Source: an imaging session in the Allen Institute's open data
# VIP cells on a second day with new pictures: some answer the flash, others the gap

The VIP interneurons of visual cortex are often treated as one voice, which reports that the animal is running or that something unexpected has happened. In this mouse, in only its second session with a set of photographs, they did not act as one. Of 39 cells, 16 became active when a picture appeared, while 13 fell back during the picture and rose in the blank that followed. Nearly all cared which picture it was, including the cells that rose after it had gone. After a few repeats, they together identified the picture, out of eight, 70% of the time.

## The cells and the experiment

VIP cells are inhibitory neurons named after the vasoactive intestinal peptide they make. Other work shows that they and somatostatin interneurons inhibit each other. Because somatostatin cells inhibit the dendrites of pyramidal neurons, an active VIP cell can release a small patch of cortex from inhibition (reviewed in Frontiers in Neural Circuits, 2020, PMC7296096).

Experience changes when VIP cells fire. Novel images drive them. Familiar images suppress them, and their activity then climbs between images, especially when one is left out (Garrett and colleagues, eLife, 2020). This session lies between those conditions. The mouse, a seven-month-old male, had learned to report changes among other pictures and had met the present eight in one earlier session. On this day the lick spout was withdrawn and nothing could be earned.

For an hour, a picture appeared for a quarter of a second, followed by half a second of grey. Each picture ran for ten or more such cycles before another replaced it. There were 356 such changes, and 175 flashes were omitted. Five minutes of grey came before and after, and a 30-second film was shown ten times at the end. The mouse ran for 88% of the hour, at a median 22 cm/s, so what follows mostly describes a running animal.

Calcium was imaged with GCaMP6f at 150 and 225 µm below the surface, in 18 cells of primary visual cortex (V1) and 21 of the neighbouring lateromedial area (LM). Activity is given as percent fluorescence above a cell's resting level, and differences as percentage points. All measurements come from this one session. The mechanisms offered are interpretations, since no other cell type was recorded.

## Neighbouring cells work in opposite phase

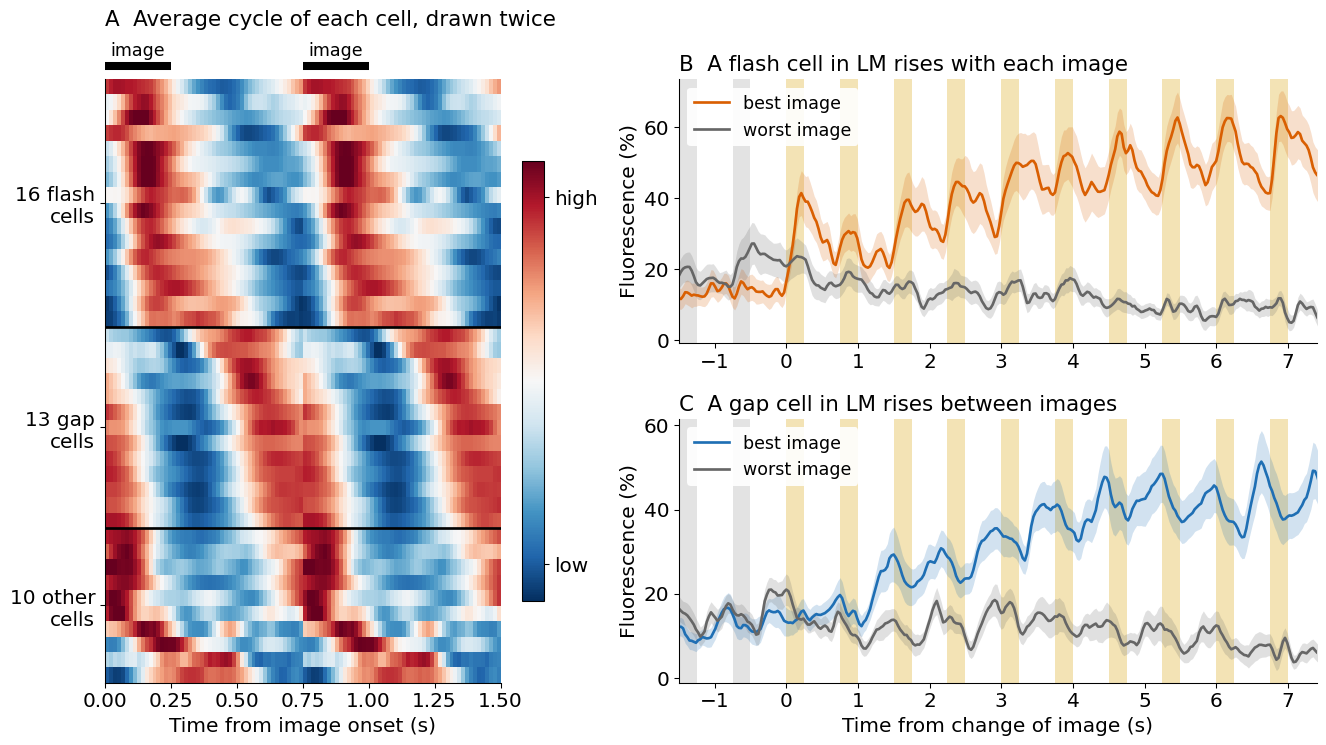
Thirty-six of the 39 cells followed the rhythm of the flashes, but at different points in the cycle (panel A). The 16 "flash cells" rose by an average of 2.6 points at picture onset and peaked after about 0.17 s. The 13 "gap cells" fell by 1.7 points over the same interval, reached their low near 0.3 s, and climbed through the grey to peak near 0.6 s. Panels B and C show one of each, with flashes of a new picture shaded yellow.

Timing was a steady trait. All 29 of these cells responded in the same direction in both half hours, and at most one cell was raised by one picture's onset and lowered by another's. The groups may still be the ends of a continuum, because six of the remaining cells peaked in between, just as the picture arrived.

Location did not sort them. V1 held six flash cells and seven gap cells, and LM held ten and six. Both kinds occurred at both depths, as close as 51 µm apart. Flash cells were somewhat more common in the shallower planes, but not beyond chance.

Flash cells resemble the published response to novel images and gap cells the response to familiar ones. The likely mechanism is a cell-by-cell balance between excitation from pyramidal neurons and inhibition that the same picture recruits, perhaps from somatostatin cells. Where inhibition wins, the cell must wait for the picture to end. It is tempting to see a population halfway through becoming familiar with the pictures. That is a guess: one session cannot distinguish cells in transition from fixed subtypes.

## The cells tell the pictures apart

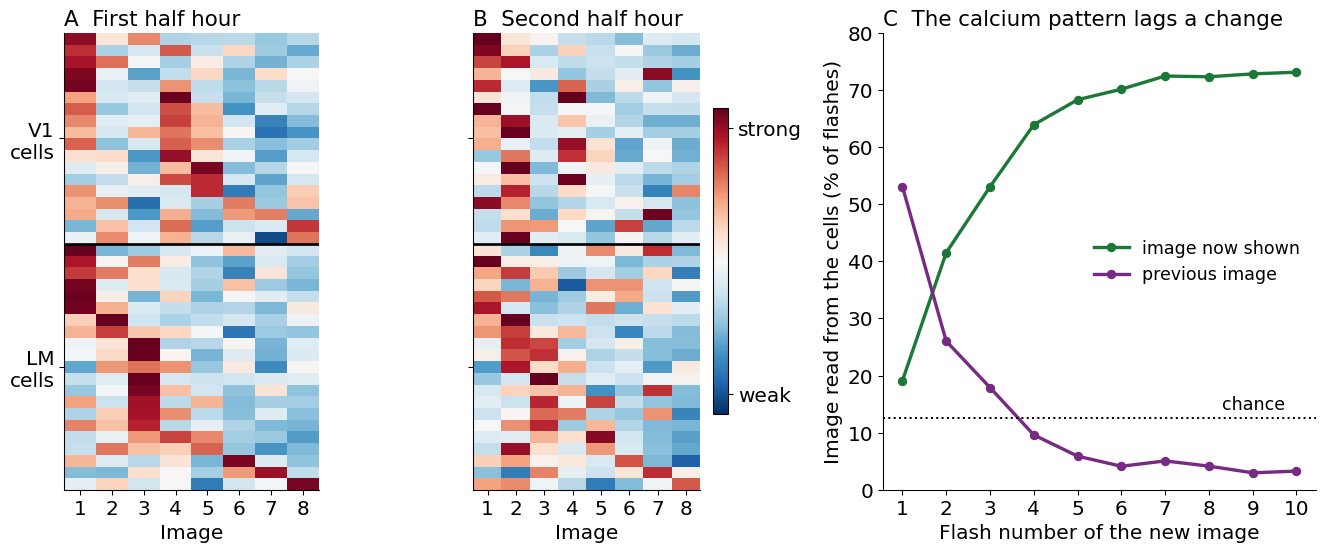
Thirty-eight of the 39 cells were more active with some pictures than others. The median cell stood at 18% during repeats of its best picture and 7% during its worst, measured on trials other than those used to rank them. That difference is about four times the cell's average rise and fall within a flash cycle.

Part of the preference was shared. Three pictures held the population at 8–9%, and the other five at 12–15% (panels A and B, where each row is a cell and pictures run from most to least effective). Part was individual, since every picture was the favourite of at least one cell. From the fifth repeat onward, one flash cycle of activity identified the picture in 70% of held-out cases, against 12.5% by chance. Most of this lay in levels sustained over seconds; faster changes alone gave 29%. Running, pupil, gaze and brain motion together identified it only 22% of the time, and discounting them left the cells at 68%. Stray screen light is not the explanation either, since activity during the grey alone gave 63%.

Gap cells were selective in the blank itself. They climbed 4.1 points during the grey after their best picture and 1.0 after their worst, and 12 of the 13 showed a difference in this direction. Leftover calcium can only fall, so a climb implies fresh activity, shaped by a picture no longer on the screen. A rebound from picture-specific inhibition could produce it, as could excitation from pyramidal cells that respond when a picture ends.

Preferences largely lasted the hour. A cell's profile across the eight pictures correlated at a median of 0.81 between half hours, close to the 0.87 for random halves. Twenty cells kept the same favourite, where trial-to-trial variability alone would leave about 25. Eight changed their profile by more than that variability allows, although the focus probably drifted too, so this need not be plasticity.

VIP cells are broadly tuned to grating orientation (Frontiers in Neural Circuits, 2015, PMC4460767). The present result need not conflict with that. A cell that pools its neighbours indiscriminately would still distinguish photographs that put different amounts of contrast in its part of the visual field. Even so, the disinhibition these cells supply should differ from picture to picture.

## The old picture lingers, perhaps as calcium

After a change, the population was slow to switch (panel C above). During the first cycle of a new picture, its pattern pointed to the previous picture 53% of the time and to the current one only 19%. The current picture reached 42% on the second flash and 64% on the fourth. At the end of an omission, about a second after anything had been shown, the cells still identified the last picture half the time.

This looks like the short-term memory that the task requires, but the evidence favours something plainer. The old pattern faded and the new one grew with the same time constant, 1.6 s, as expected if a slow signal is summing successive flashes. The brief rises within each cycle followed the new picture from its first flash. Nor did a blank screen clearly protect the pattern: 76% of it survived an omission and 65% survived a new picture, a difference within sampling error. The slow signal could be calcium, since large transients took a median of 1.7 s to decay. But that time includes any continued firing, and brief responses halved within half a second, so a slowly fading input is also possible. The session does not show that spiking holds a memory.

## A change earns one large response and then a small one

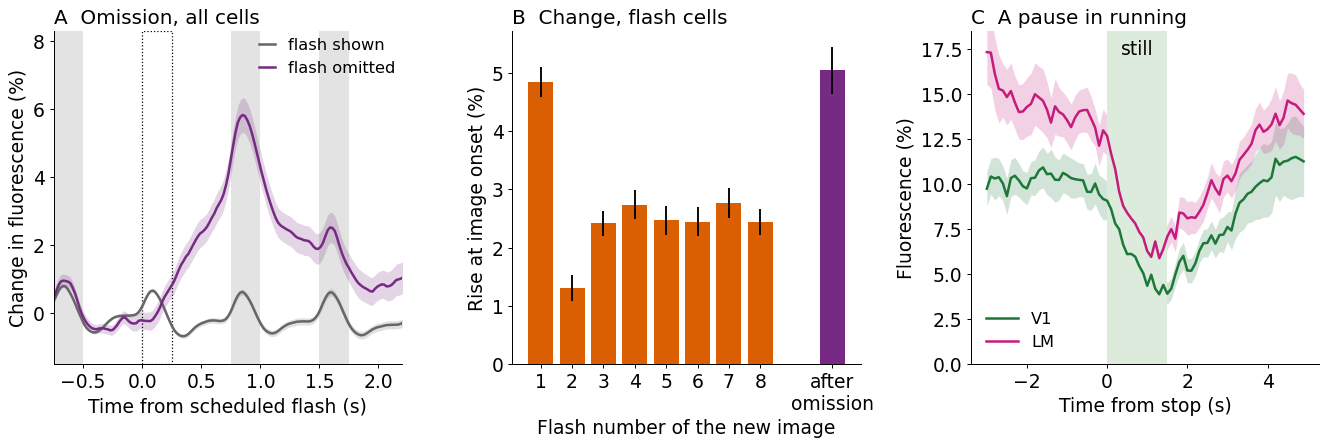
Although no reward was at stake, flash cells marked each change of picture (panel B). They rose 4.8 points on the first flash of a new picture, against 2.6 on later repeats, and all 16 showed the increase. At moments when a change could have come but did not, they rose about the usual amount, 2.8 points. A new picture was not required, however: the same picture returning after an omission raised them just as much, about 5 points.

The response to a new picture did not decline smoothly. The second flash produced only 1.3 points, half the settled value, and the third was back to normal. Fourteen of the 16 cells showed this dip. It remained, though shallower, when the mouse ran throughout (2.0 against 2.9 points). A much slower decline followed. In 48 long runs of one picture, population activity slipped from 12.7% at the fifth to eighth flashes to 10.3% beyond the sixteenth.

Fresh or rested inputs probably explain the large responses after both changes and omissions. Adaptation that only accumulates cannot explain a dip followed by recovery. One guess is that the strong first volley depletes the excitatory synapses, or recruits inhibition, for about a second.

## Omissions recruit both kinds of cell

When a flash was left out, 22 of the 39 cells climbed beyond their usual course, by a median of 5.9 points. They included 12 of the 18 V1 cells and 10 of the 21 in LM. The population peaked 0.85 s after the missing flash was due (panel A above; the dotted box marks the omission). That peak includes the returning picture, which drove the flash cells higher while cutting the gap cells off. Running speed did not change detectably. The population's climb showed no trend over the hour and no detectable dependence on which picture was missing.

Garrett and colleagues found little omission activity with novel images. Here it was plain in the second session with the pictures, and without a task. It also cut across the division by phase: seven of the 16 flash cells climbed, as did eight of the 13 gap cells. A cell could therefore show the "novel" and the "familiar" signature at once.

The climb need not signal a broken prediction. In gap cells it began during the ordinary gap. Five minutes of plain grey held the population at 19–24%, against 12% among the flashes, and cells with larger climbs tended to gain more (rank correlation about 0.4 for each grey period). These facts suggest release from suppression, in line with electrical recordings in which visual cortical firing ramps straight through an omission (Science Advances, 2025, PMC12094227). Against the simplest version of that account, the responding cells' climb steepened from about 4 to 9 points per second around the time the flash was due, and flash cells began to climb only then. With only one flash interval, expectation and delayed recovery cannot be separated.

## Running keeps the population switched on

VIP cells are known to be activated by locomotion (eLife, 2016, PMC5030095). In this near-constant runner, the effect showed in the pauses (panel C above). Across 47 longer stops, activity fell from 12.4% to 5.6% within a second and a half, and it fell in 38 of the 39 cells. Activity grew with speed up to about 20 cm/s and then levelled off.

Visual responses shrank as well. Flash cells rose 2.9 points per flash during running and 0.9 when the mouse was nearly still. The omission climb, averaged over all cells, fell from 4.1 to 1.8 points, though only 18 omissions came during near stillness.

The mouse seldom stopped for long. Running and pupil size predicted 3–4% of the median cell's flash-to-flash variance and the stimulus sequence predicted 6%. The stimulus was the better predictor in 32 cells, but for the population average behaviour did at least as well (18% against 15%). A plausible mechanism is a steady depolarisation during running, perhaps by acetylcholine, which brings the cells close enough to threshold for visual input to matter. The pupil narrowed by 3% at stops, so movement and arousal cannot be told apart here.

## Neighbours burst together

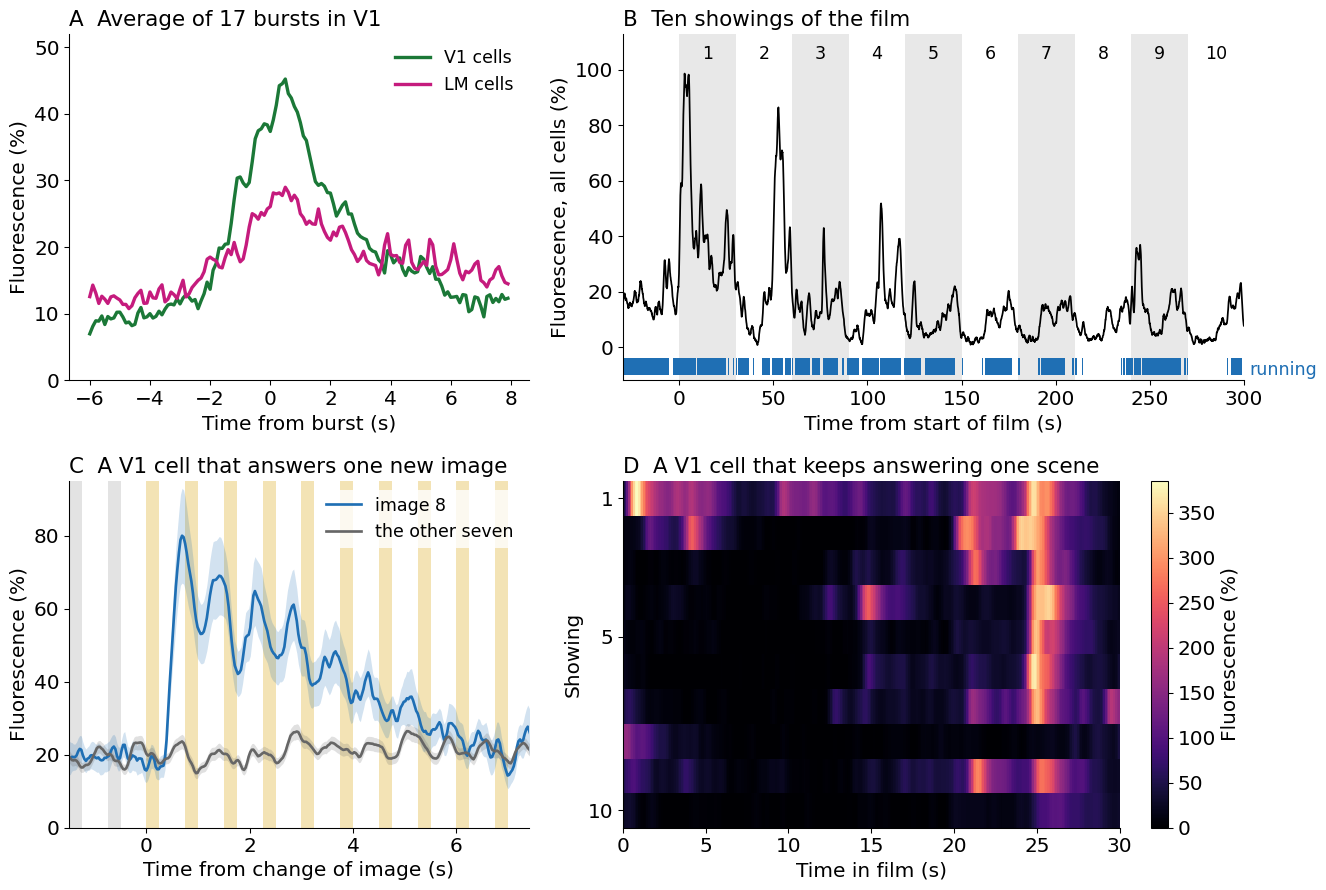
Seventeen times in V1 and seven times in LM, at least a third of the area's cells rose far above the level expected from stimulus and behaviour. Independent cells would almost never have done so, though the counts depend heavily on the threshold. The bursts lasted about 3 s and occurred with many different pictures, during running. Their timing did not look random. About three quarters fell on the fourth to ninth flashes of a picture, which made up 45% of the hour. Nine in ten came within six seconds after a brief pause, against half of all running moments.

Bursts were strongest locally (panel A). When its neighbours burst, a V1 cell gained 30 points while LM cells gained 13. In the few LM bursts, the local gain was 19 points and the gain in V1 was 9. Only one event counted as a burst in both areas.

Everyday fluctuations had the same geography. With stimulus and behaviour discounted, pairs of cells correlated at 0.19 within V1, 0.12 within LM and 0.08 between the areas. Within an area, correlation fell from 0.19 for cells less than 100 µm apart to 0.12 beyond 200 µm. V1 pairs at different depths were almost as closely coupled as V1 pairs overall, which argues against light simply spilling between adjacent cells.

These cells thus seem to receive a widespread drive that is amplified locally. Shared pyramidal input could do this. So could the loop with somatostatin cells, in which a few active VIP cells would lift inhibition from the rest.

## The film's effect fades after two showings

The strongest population activity of the session, about 100%, came in the first seconds of the film (panel B above). The first showing averaged 44%, nearly four times the level during the flashed pictures. The second averaged 26% and included a surge to 87%, at a scene that had drawn much less the first time. The remaining eight averaged between 8% and 16%.

The mouse rested more during later showings, but this does not explain the decline. On the ninth showing it ran as fast as on the first (20 against 19 cm/s) with the same pupil size. Activity was nevertheless only 15%, and lower in 37 of the 39 cells. Nor was any end to a grey screen sufficient, since the start of the flashes had raised activity only from 19% to 22%.

The same film closes other sessions of this protocol, so it was probably not new to the mouse. The cells may have been answering what was new in the last few minutes, through motion-sensitive inputs that then adapted, or through a brief alerting signal. The transition happened once, so this is a single observation.

## Two specialists, and no silent cells

One gap cell in V1 singled out the arrival of the picture that drove the population least (panel C above). When that picture first replaced another, the cell did nothing while it was on the screen. It then leapt from 19% to an average of 80%, peaking 0.7 s after onset. A large response came on 26 of 44 such changes and faded over about eight repeats. This one interneuron combined picture identity, recency and disappearance, as it might if a few strongly adapting inputs dominated it.

Another V1 cell kept answering one scene of the film (panel D). About 25 s in, it reached 270–370% on eight of the ten showings, each time after the mouse had been running in the preceding seconds. It failed or responded weakly only in the two showings that the mouse mostly sat through. It also had the largest omission climb of all, 15 points, and among the weakest coupling to its V1 neighbours. It may be a different VIP subtype, but nothing here identifies it.

No cell ignored everything. The nearest was a V1 cell with no picture preference and an omission climb of under 2 points. It had produced large transients during the opening grey, then lost 60% of its resting brightness above the surrounding tissue, so it probably slipped out of focus. By that measure 15 cells dimmed by more than half over the hour and seven brightened by more than half, which makes slow changes in response size unsafe to read as learning. Truly silent VIP cells would probably not have been detected, so all the fractions here describe the active ones.

